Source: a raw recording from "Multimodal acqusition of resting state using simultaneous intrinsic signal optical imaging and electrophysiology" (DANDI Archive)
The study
The collection holds 35 sessions from the sensorimotor cortex of two anesthetized squirrel monkeys, recorded at rest with intrinsic signal optical imaging and a 32-channel linear electrode array simultaneously. It was made so that spontaneous blood-related fluctuations can be compared with local neural activity.

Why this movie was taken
It is one session of many, not chosen for its content and possibly uneventful. Adult male monkey W (6 years), array at a motor/premotor site, no stimulus, no dye. Left: still reference photo of surface vessels, contrast-stretched and repeated in every frame. Right: 630 nm reflectance change (dR/R); mid-gray is no change, darker usually means more deoxygenated hemoglobin, brighter less: a slow, indirect sign of neural activity, without single-cell resolution. Harsh black-and-white speckle is likely glare, electrode or noise. 160 frames, 1 s apart, 0-159 s of the clip: an excerpt (raw frames 289-608 of 1810, 2 averaged per frame, 0.7 px smoothing). The authors had already processed the data, apparently filtering to slow fluctuations. Fixed contrast -0.045% to +0.045%; no motion correction added; spatial scale not recorded; view may be rotated or mirrored. The electrical recording is not shown.

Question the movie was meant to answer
Does reflectance change across the cortical surface at rest, and if so where, when and in what spatial pattern, in tissue and along vessels?

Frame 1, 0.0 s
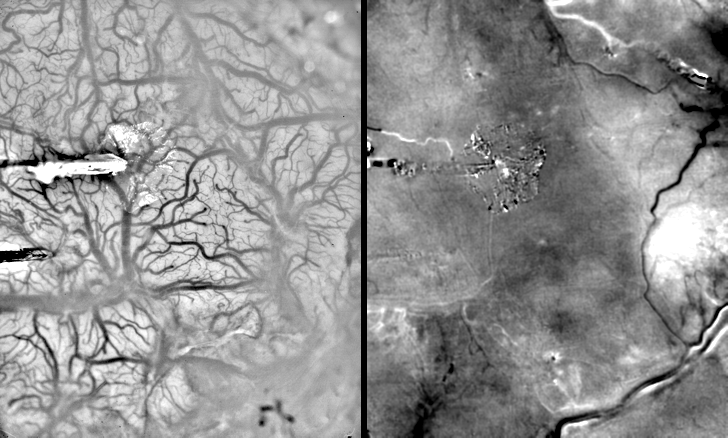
This is living motor/premotor cortex in an anesthetized squirrel monkey, seen from above through its own blood. Arteries on the surface feed penetrating arterioles and capillaries among the neurons, and veins collect the blood; the reference photo shows this branching network around the inserted array. When neurons and astrocytes raise local activity, oxygen use and dilation of arterioles alter the balance of oxygenated and deoxygenated hemoglobin. At 630 nm deoxyhemoglobin dominates absorption, so the map mostly follows oxygenation, smeared over many cells and delayed by seconds. With no stimulus, the recording asks how this balance drifts by itself.

At this moment the cortex is not uniform. Central tissue beyond the array holds slightly darker, diffuse patches, consistent with relatively more deoxyhemoglobin, while a strongly bright domain lies beside a dark, winding vessel at the far side, suggesting less deoxyhemoglobin there. These are differences from the rest of the field, whose average sits at neutral, so surplus and deficit are relative. Vessels differ too: the large trunk below the array and its ascending branch are faintly bright, whereas some small branches beyond the trunk are dark. The paired dark and bright edges of the large vessel near the corner could instead reflect pulsation or brain movement. One frame cannot separate neural coupling from vasomotion.

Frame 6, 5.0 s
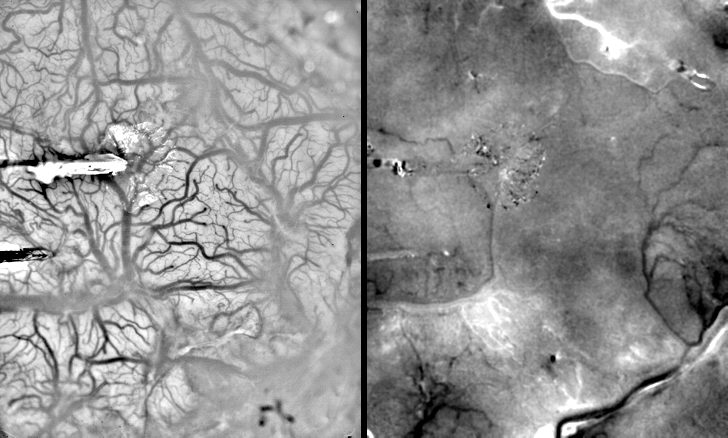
The far-side cortex is losing its oxygenated surplus. The bright domain beside the winding vessel fades steadily over these five seconds until it is near or below neutral, with fine dark vessels emerging across it. The upper part of that winding vessel loses its darkness in parallel. This pairing suggests, without proving, an artery that was dilated: a wider column of blood absorbs more light, while the tissue it feeds receives more oxygen than it uses. Relaxation toward resting calibre would then reduce both signals, as in vasomotion.

Other territories follow different time courses. The central dark patches deepen around 1–2 s and then weaken, while tissue at the trunk's junction below the array brightens, mainly after 2 s. The ascending branch turns from faintly bright to dark, and a small branch beside the array does the same. These opposing changes do not rule out a systemic swing: the field average stays near neutral throughout, so a change common to all of the cortex would not show, and one region brightening makes the rest look darker. What they do show is that territories differ from each other. Local neural drive remains possible.

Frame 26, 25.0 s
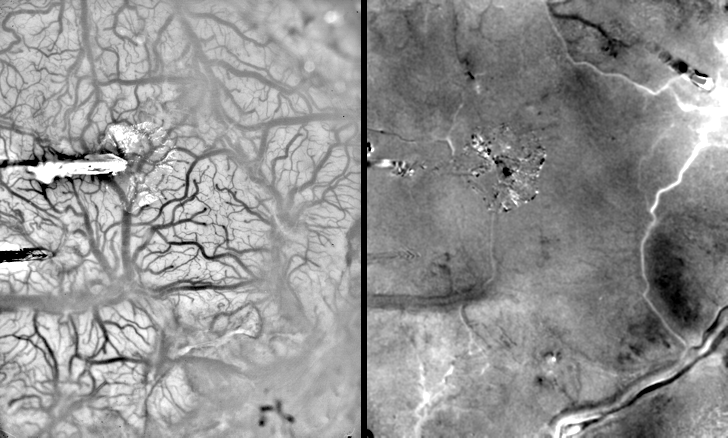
The far-side cortex swings through a full cycle of oxygenation, which strengthens the vasomotion reading. Its tissue darkens further to about 8 s and rebounds to bright by 15–18 s; the oval beside the lower winding vessel then darkens again by 24–25 s, while tissue around the upper segment turns bright. That is roughly 16 s between troughs in the oval, although slow filtering can make fluctuations look more rhythmic. The upper winding vessel runs largely opposite to the oval, bright at 8–12 s, dark at 18 s and strongly bright by 22–25 s. This fits an arteriole whose smooth muscle constricts, thinning the absorbing blood column and reducing oxygen supply, then dilates and constricts again. At 8 s, however, its lower segment stays dark, so tone probably changes at different times along it.

Other vessels keep their own timing. Below the trunk, branches and tissue go from dark to bright together around 18–22 s, perhaps as better-oxygenated blood drains, while the trunk turns dark. The staggering shows that arterial territories change separately, but not whether a systemic swing lies beneath them; neural drive remains untested.

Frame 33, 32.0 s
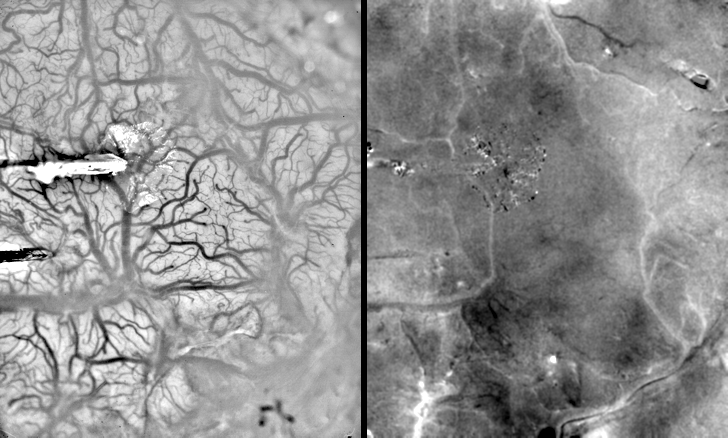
The far-side cortex regains oxygenated blood, and the swing reverses again. The dark oval beside the lower winding vessel lightens from about 25 s and is neutral to bright by 29–32 s, with fine bright vessels running through it. The upper winding vessel turns at nearly the same moment: its brightness is greatest at 23–25 s, weakens steadily from then, is faint by 30 s and gives way to a thin, broken dark line. A constricted arteriole relaxing while its tissue refills would look like this, and the two start together too closely to say which leads. The lower segment, however, stays bright beside recovering tissue, so this stretch does not control the oval alone.

Around the trunk, the cortex moves the other way. The trunk and ascending branch brighten while nearby tissue darkens and fine dark branches, probably venules, emerge at the junction. The trunk may therefore contain an artery that constricts and reduces supply, but the reference photo does not settle whether it is artery, vein or both side by side. Opposite phases show that the two territories differ; a regional delay, or a shared change that a map of differences cannot show, remains possible.

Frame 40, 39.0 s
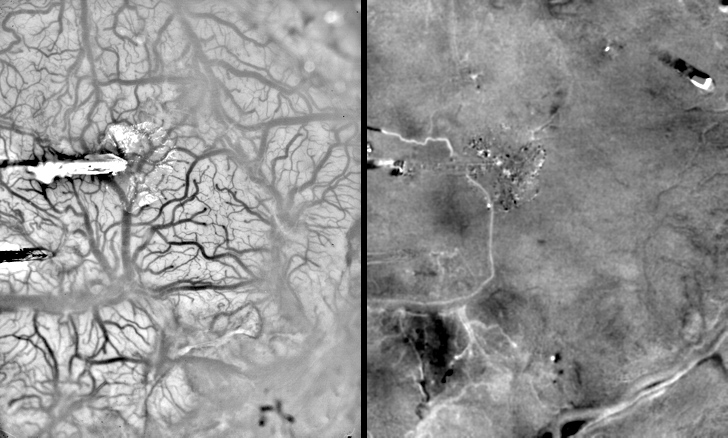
The far-side cortex gives up its oxygenated surplus again, but only shallowly: the oval is brightest near 31 s, fades from about 32 s and dips slightly below neutral at 36–38 s, as fine dark vessels, probably venules, appear, before edging back to neutral by 39 s. The lower winding vessel follows, still bright at 36 s, faint at 37 s and thinly dark by 39 s. Vessel and tissue now fade in the same direction, with tissue crossing neutral a few seconds earlier, which weakens the earlier arteriole reading for this segment. A vein carrying away less oxygenated blood would also lag this way, though an arteriole redilating after its tissue loses supply remains possible.

Around the trunk, deoxygenation moves between neighbouring territories. The dark tissue at the junction peaks near 34 s and weakens, while a sharply bounded patch below the trunk darkens strongly by 36 s and persists. The trunk, ascending branch and fine lower branches are bright by 39 s, consistent with constricted arteries, but tissue around some bright branches is not dark, so constriction alone does not explain the pattern.

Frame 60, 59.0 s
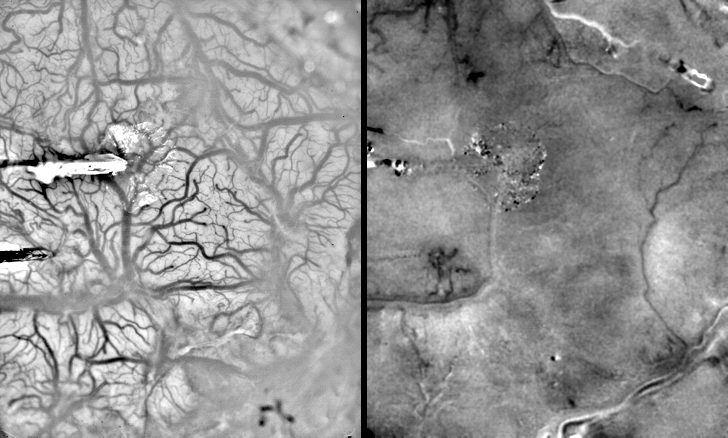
The far-side cortex runs through another oxygenation cycle, and the winding vessel again behaves like an arteriole. It darkens along its length by 42 s beside fairly bright tissue; its upper part is darkest at 44–45 s, just after the oval is brightest and as the oval begins to lose oxygenated blood. By 49–52 s the vessel and its side branches are bright and the oval dark. The relation then reverses: the oval is bright at 56 s, with the upper vessel dark and the lower segment following by 59 s. Constriction and redilation fit this better than the venous drainage suggested at 39 s, since a vein draining deoxygenated tissue should not brighten then. With a shallow trough near 37 s between the deep ones near 24 and 50 s, the oval keeps a fairly regular spacing of 13–16 s while its depth varies, as vasomotion can, although filtering favours this band.

Central cortex also darkens around 49–56 s, then recovers. The patch below the trunk regains oxygenated blood, mostly by 46 s, while the trunk goes from bright to dark by 56–59 s, consistent with relaxing arterial tone. Neural drive remains untested.

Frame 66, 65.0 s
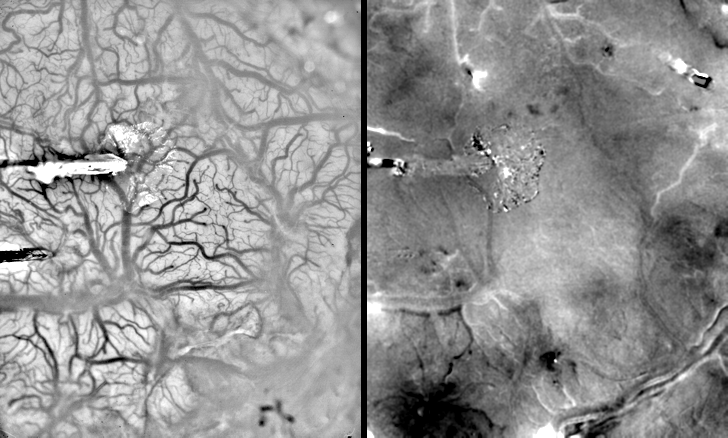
The far-side cortex spends its oxygenated surplus quickly, and the winding vessel constricts with it. The oval is fading by 60 s and near neutral at 61 s, then deoxygenates from its outer part, with the darkest tissue by 64 s. The upper vessel thins at 60 s and turns bright from 61 s, starting at its far end, while the lower segment stays dark though fainter. Constriction beginning upstream and cutting supply fits, but the oval fades as early as the vessel, so other feeders or oxygen use may contribute.

Distant territories shift at nearly the same time. A patch below the trunk darkens sharply at 61–62 s, with fine dark vessels converging on it, and a vessel above the array goes from dark to bright. Central cortex instead gains oxygenated blood. A shared trigger acting unevenly on local tone is possible, but opposite tissue changes are partly expected in a map whose average stays at neutral, so they are weak evidence for it. The trunk brightens while its ascending branch darkens, so the two, which brightened together earlier, do not share one tone.

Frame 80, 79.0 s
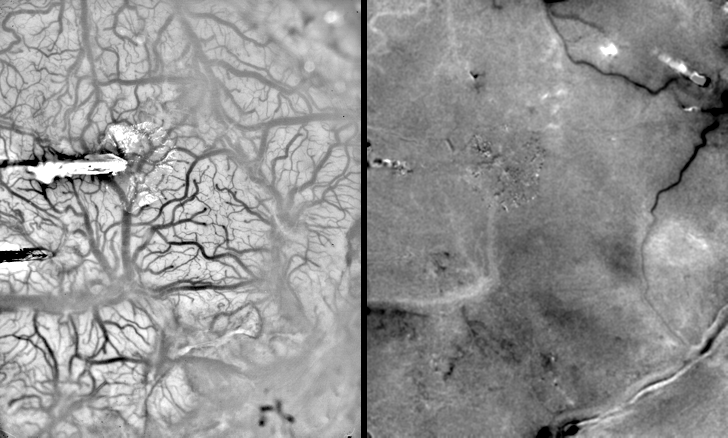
The far-side cortex refills with oxygenated blood as its supplying vessels appear to dilate. The oval loses its deoxygenated core by 70-74 s, then turns bright at 77 s and brighter at 79 s. The upper winding vessel fades from strongly to faintly bright over the same seconds, then darkens abruptly by 77 s, strongest at its far end and tapering toward the oval; by 79 s the dark column reaches farther. A neighbouring branch near the corner darkens earlier, from about 72-74 s. This order suggests smooth-muscle relaxation spreading along an arterial tree, though flow direction is unmeasured. Because the vessel begins losing its brightness when the oval begins recovering, at about 65 s, its gradual relaxation could account for the slow early recovery as well as the fast later one.

Central cortex moves oppositely: its bright zone contracts toward the lower winding vessel by 72-74 s, then gives way to dark patches, one directly across the vessel from the bright oval. Such neighbouring opposites show a sharp boundary between supply territories, whatever the field as a whole is doing. The deoxygenated patch below the trunk largely dissipates by 77 s, while the ascending branch brightens from about 72-74 s, rejoining the trunk's phase.

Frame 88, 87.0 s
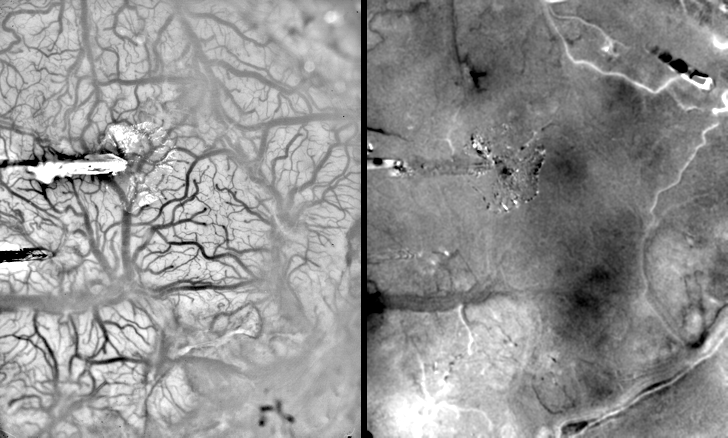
The cortex below the trunk takes on a large surplus of oxygenated blood, the strongest of this interval. From 82 s it brightens first in its far corner, around converging fine vessels, and by 86-87 s the surplus reaches the trunk. Small branches there turn from dark to bright with the tissue, suggesting venules carrying off blood that has lost less oxygen. The trunk darkens from its outer end at 83 s and almost to the junction by 87 s, as a dilating artery would, but after the tissue began recovering, so other feeders probably contribute. The ascending branch only fades, again keeping a different tone.

Central cortex deoxygenates beside this patch, its dark focus deepening through 86 s, so supply or oxygen use is locally unequal. On the far side, fine dark vessels cross the oval by 83-84 s; the corner branch fades first and the upper winding vessel turns bright by 86 s, suggesting constriction in the same order as the earlier dilation. Neural drive remains untested.

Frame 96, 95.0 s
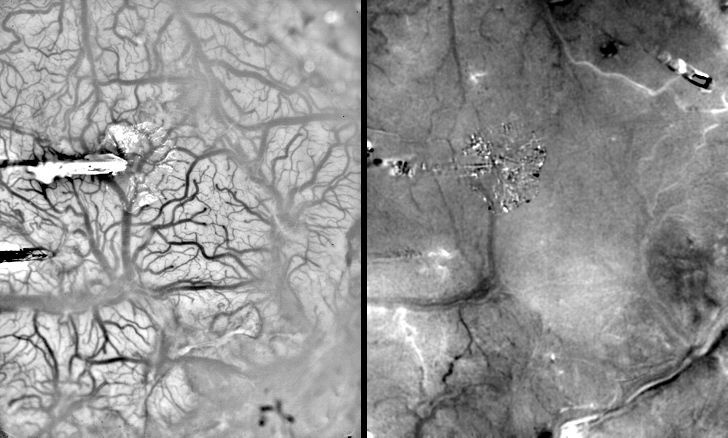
A dilation-like change travels along the trunk into its ascending branch, and the central cortex beyond the junction refills with oxygenated blood. The trunk's darkening, first seen at its outer end at 83 s, concentrates at the junction by 90-92 s and climbs the branch. Central tissue brightens from the junction outward as its dark foci dissolve by 91 s, leaving a broad surplus by 94-95 s. The trunk's outer part is then already narrowing and paling, so constriction may follow the same order. The ascending branch's "different tone" at 87 s may therefore have been partly a delay of several seconds.

Below the trunk, the surplus shifts toward the trunk by 90-91 s, then collapses from the far corner by 94-95 s. A small branch there turns from bright to dark, beginning while nearby tissue is still bright, so simple venous drainage fits poorly. The far-side oval deoxygenates by 94 s, after its winding vessel's bright phase, consistent with delayed loss of supply.

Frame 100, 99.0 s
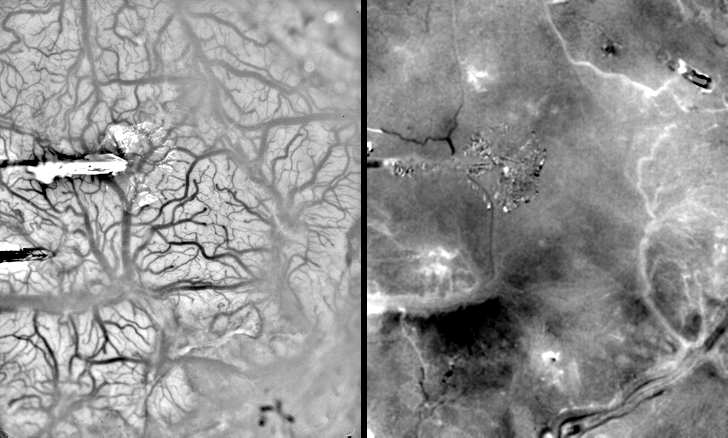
Constriction appears to follow the trunk's earlier dilation along the same path, and cortex on both sides of the junction loses oxygenated blood. The trunk pales from its outer end by 96-97 s and is bright almost to the junction by 99 s, while the ascending branch narrows from a broad dark band to a thin dark line. This supports a delayed change in arterial tone spreading from trunk to branch.

Tissue against the trunk deoxygenates abruptly from 95-96 s and is very dark by 99 s, so closely with the paling trunk that neither can be said to lead. The small branch there darkens most at 96-97 s, before the surrounding patch is darkest, so it may be a venule receiving deoxygenated blood from deeper or neighbouring tissue. Beyond the junction, the central surplus gives way to a dark focus by 98-99 s.

On the far side, the winding vessel brightens along its length, yet the oval's dark core shrinks. Here tissue recovers without any visible dilation of that vessel, implying other feeders or falling oxygen use.

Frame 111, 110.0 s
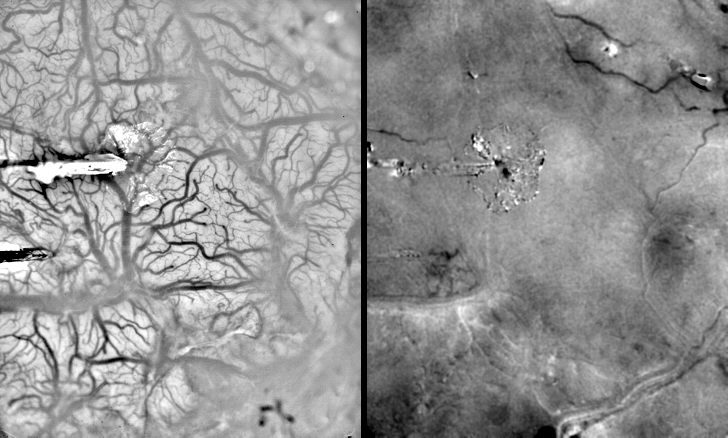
The cortex against the trunk regains oxygenated blood, while the trunk's constriction appears to spread into its branches. The ascending branch loses its dark line by 106-108 s and is faintly bright by 110 s, roughly ten seconds behind the trunk. A small branch below the junction brightens from 103 s while its tissue is still dark, as a constricting arteriole would. That tissue then recovers even though the branch stays bright, so other feeders or lower oxygen use must contribute. Above the trunk, tissue instead goes from bright to dark, with fine dark vessels, probably venules, by 108-110 s.

On the far side, the oval's recovery noted at 99 s was brief and local: its upper part deoxygenates from 106 s, after the winding vessel's bright phase, suggesting delayed loss of supply. The corner branches darken first, from 103-104 s, and a thin side vessel entering above the oval goes dark only between 108 and 110 s. This repeats the order of the 70s' dilation, while the lower winding segment remains faintly bright.

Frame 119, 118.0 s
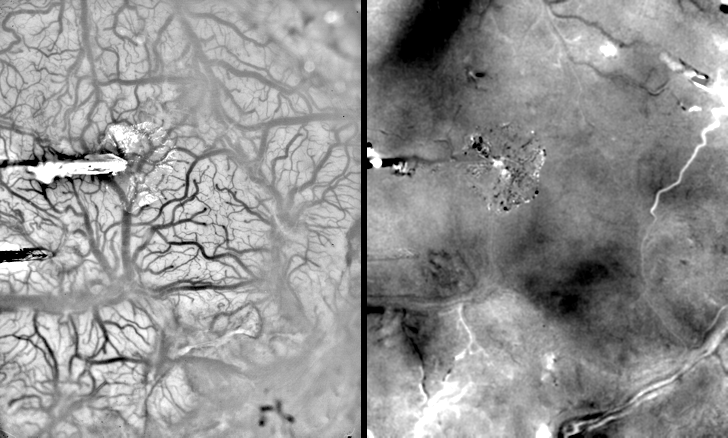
The far-side winding vessel passes a dilation-like pulse along its length and then constricts hard. It darkens and thickens by 113 s, reaching the lower segment; the "thin side vessel" of 110 s is evidently this vessel's upper part. Darkness then clears from the far end, lingers near the bend at 115 s, and gives way to strong brightness by 117-118 s. This ordered sequence supports spreading smooth-muscle tone. The oval loses its deoxygenated core as the lower segment darkens, consistent with restored supply. Tissue beside the upper segment instead deoxygenates from about 112-113 s, with fine dark branches, so that dilation does not serve all neighbours equally.

Distant territories also change sharply between 115 and 117 s. Cortex below the trunk gains oxygenated blood, most around its far-corner vessels, while the trunk's outer end begins darkening, again after tissue recovery. Two central foci deepen and merge. The very dark band above the array is probably not cortex losing oxygen: it is smooth, straight-edged and crosses vessels without following their territories, as a shadow or fluid film would. A shared trigger with unequal local responses is possible; neural drive remains untested.

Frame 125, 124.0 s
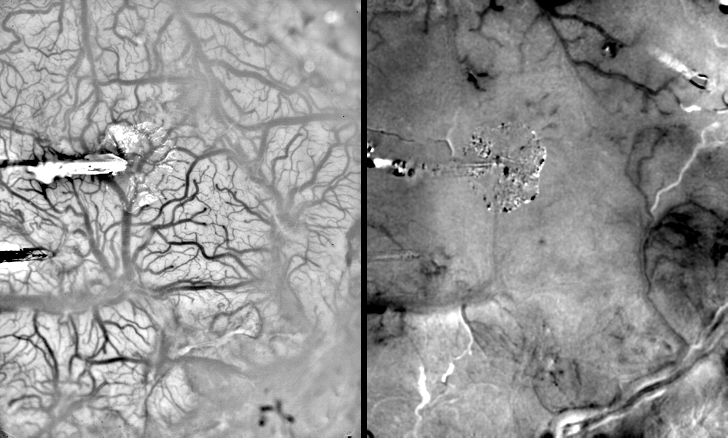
The far-side cortex loses oxygenated blood rapidly, after its upper winding vessel constricted at 117-118 s. Dark fine vessels appear in the oval at 120 s, and its upper part is strongly deoxygenated by 121-123 s. The upper vessel stays bright and ends abruptly, while the lower one turns from faintly bright to dark, joined by branches arching over the oval and others running beside the upper vessel. This corrects earlier notes: the "winding vessel" is probably at least two vessels, an arteriole above and a vein below that collects from deoxygenated tissue and drains toward the large corner vessel; the reference photo shows a broad vessel with many tributaries there. The lower segment's earlier mismatches may reflect this mixed drainage.

Central cortex does the opposite: its merged dark foci dissolve from 120 s and are gone by 124 s. Below the trunk, the surplus peaks in the far corner near 120 s and fades there first, while tissue nearer the trunk stays bright and small branches with it, as constricted arterioles would. The trunk darkens toward the junction and the ascending branch becomes faintly dark, resembling the dilation sequence of 83-92 s. The band above the array, probably a shadow, clears by 124-125 s.

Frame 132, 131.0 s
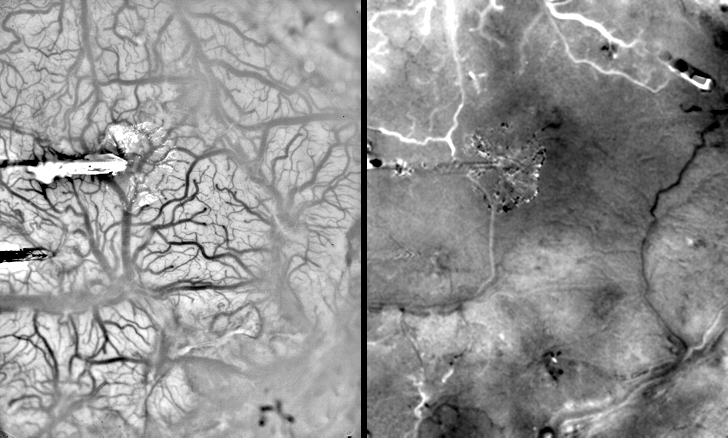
The far-side cortex refills with oxygenated blood as its upper vessel switches from constricted to dilated. The vessel's brightness peaks near 120 s and weakens; the oval starts to lighten from 123-124 s, while that vessel is still fading, and is neutral to bright by 130-131 s. The upper vessel turns thinly dark by 128 s, then thickens; the lower segment joins it as one dark line by 130 s, beside oxygenated tissue. That is arterial behaviour, so the 124 s view of the lower segment as simply a vein was too strong: an artery and vein probably run together there.

Arteries in other territories appear to constrict meanwhile. The branching vessels above and beyond the array go from dark to strongly bright, mostly between 126 and 128 s, and the ascending branch brightens too. Cortex beside the array deoxygenates from 128 s, consistent with reduced supply, yet tissue among the brightest vessels is itself bright, perhaps reflecting delay. Central cortex gains oxygenated blood around a dark focus, then fades. Judged against their own surroundings, separate arterial trees now differ in tone, though a change they all share would not be visible here; neural drive remains untested.

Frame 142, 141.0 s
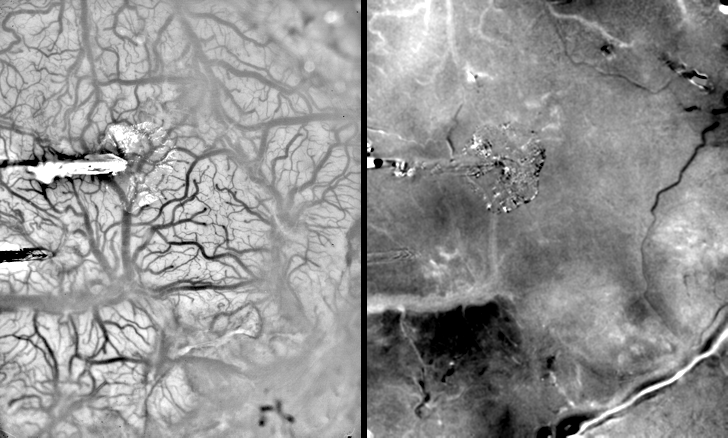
The cortex against the trunk swings from oxygenated surplus to a deficit as deep as that of 99-101 s, replaying the 96-99 s sequence. At 133-134 s its tissue and fine vessels are bright. The branch below the junction thickens and darkens by 136-139 s, the trunk pales from 138 s, and the tissue darkens alongside it, then plunges by 141 s, stopping sharply at the trunk. Constriction cutting supply fits, though trunk and tissue change too closely to order. The branch itself is bright where it leaves the trunk by 141 s, so the 99 s venule reading looks less likely than an arteriole dilating and then constricting.

On the far side, the upper vessel loses its darkness by 134 s, is faintly bright at 136 s, then turns dark again between 139 and 141 s. The oval stays oxygenated throughout, so this short constriction, if real, did not visibly cost it supply.

Above the array, arteries probably relax: bright branches fade, and one beside the array turns dark by 141 s. These near-simultaneous switches could reflect a shared trigger acting on unequal local tone.

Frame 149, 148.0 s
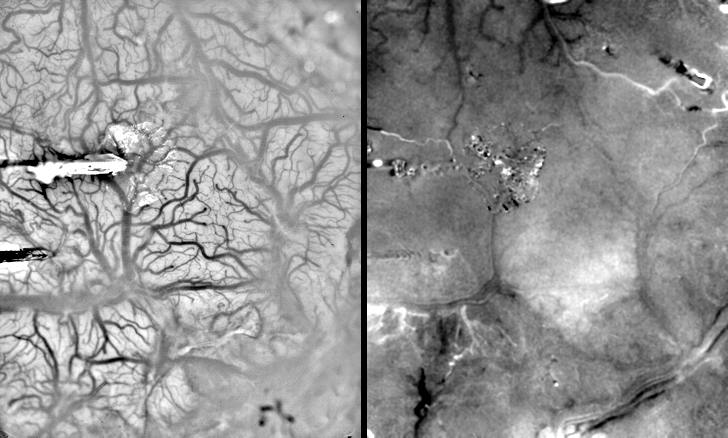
The central cortex fills with a strong oxygenated surplus before its visible arteries appear to dilate. Brightening gathers beyond the junction by 143-144 s while the trunk is still bright, then by 146-148 s spans from the ascending branch to the lower winding vessel. The junction and ascending branch darken only from about 146-147 s, so other feeders or falling oxygen use probably start it. This time the darkening appears first at the junction, not the trunk's outer end. Tissue below the trunk loses its deep deficit after 144-145 s, although branches there turn bright, as constricted arterioles would.

The far-side oval fades slowly from about 141-143 s while its upper vessel is still thickly dark, but the steep loss comes after 146 s. The vessel's darkness is greatest at 143 s, thins from 145 s and is replaced by brightness at 148 s, so its constriction may drive the steep loss though not the first slow fade.

Above the array, vessels go from bright to dark together with their tissue. Dilation alone would not deoxygenate tissue, so venous blood or delayed resupply probably contributes. Many switches cluster at 144-146 s, alongside changing edges of the large corner vessel; a shared pressure change or slight brain movement is possible.

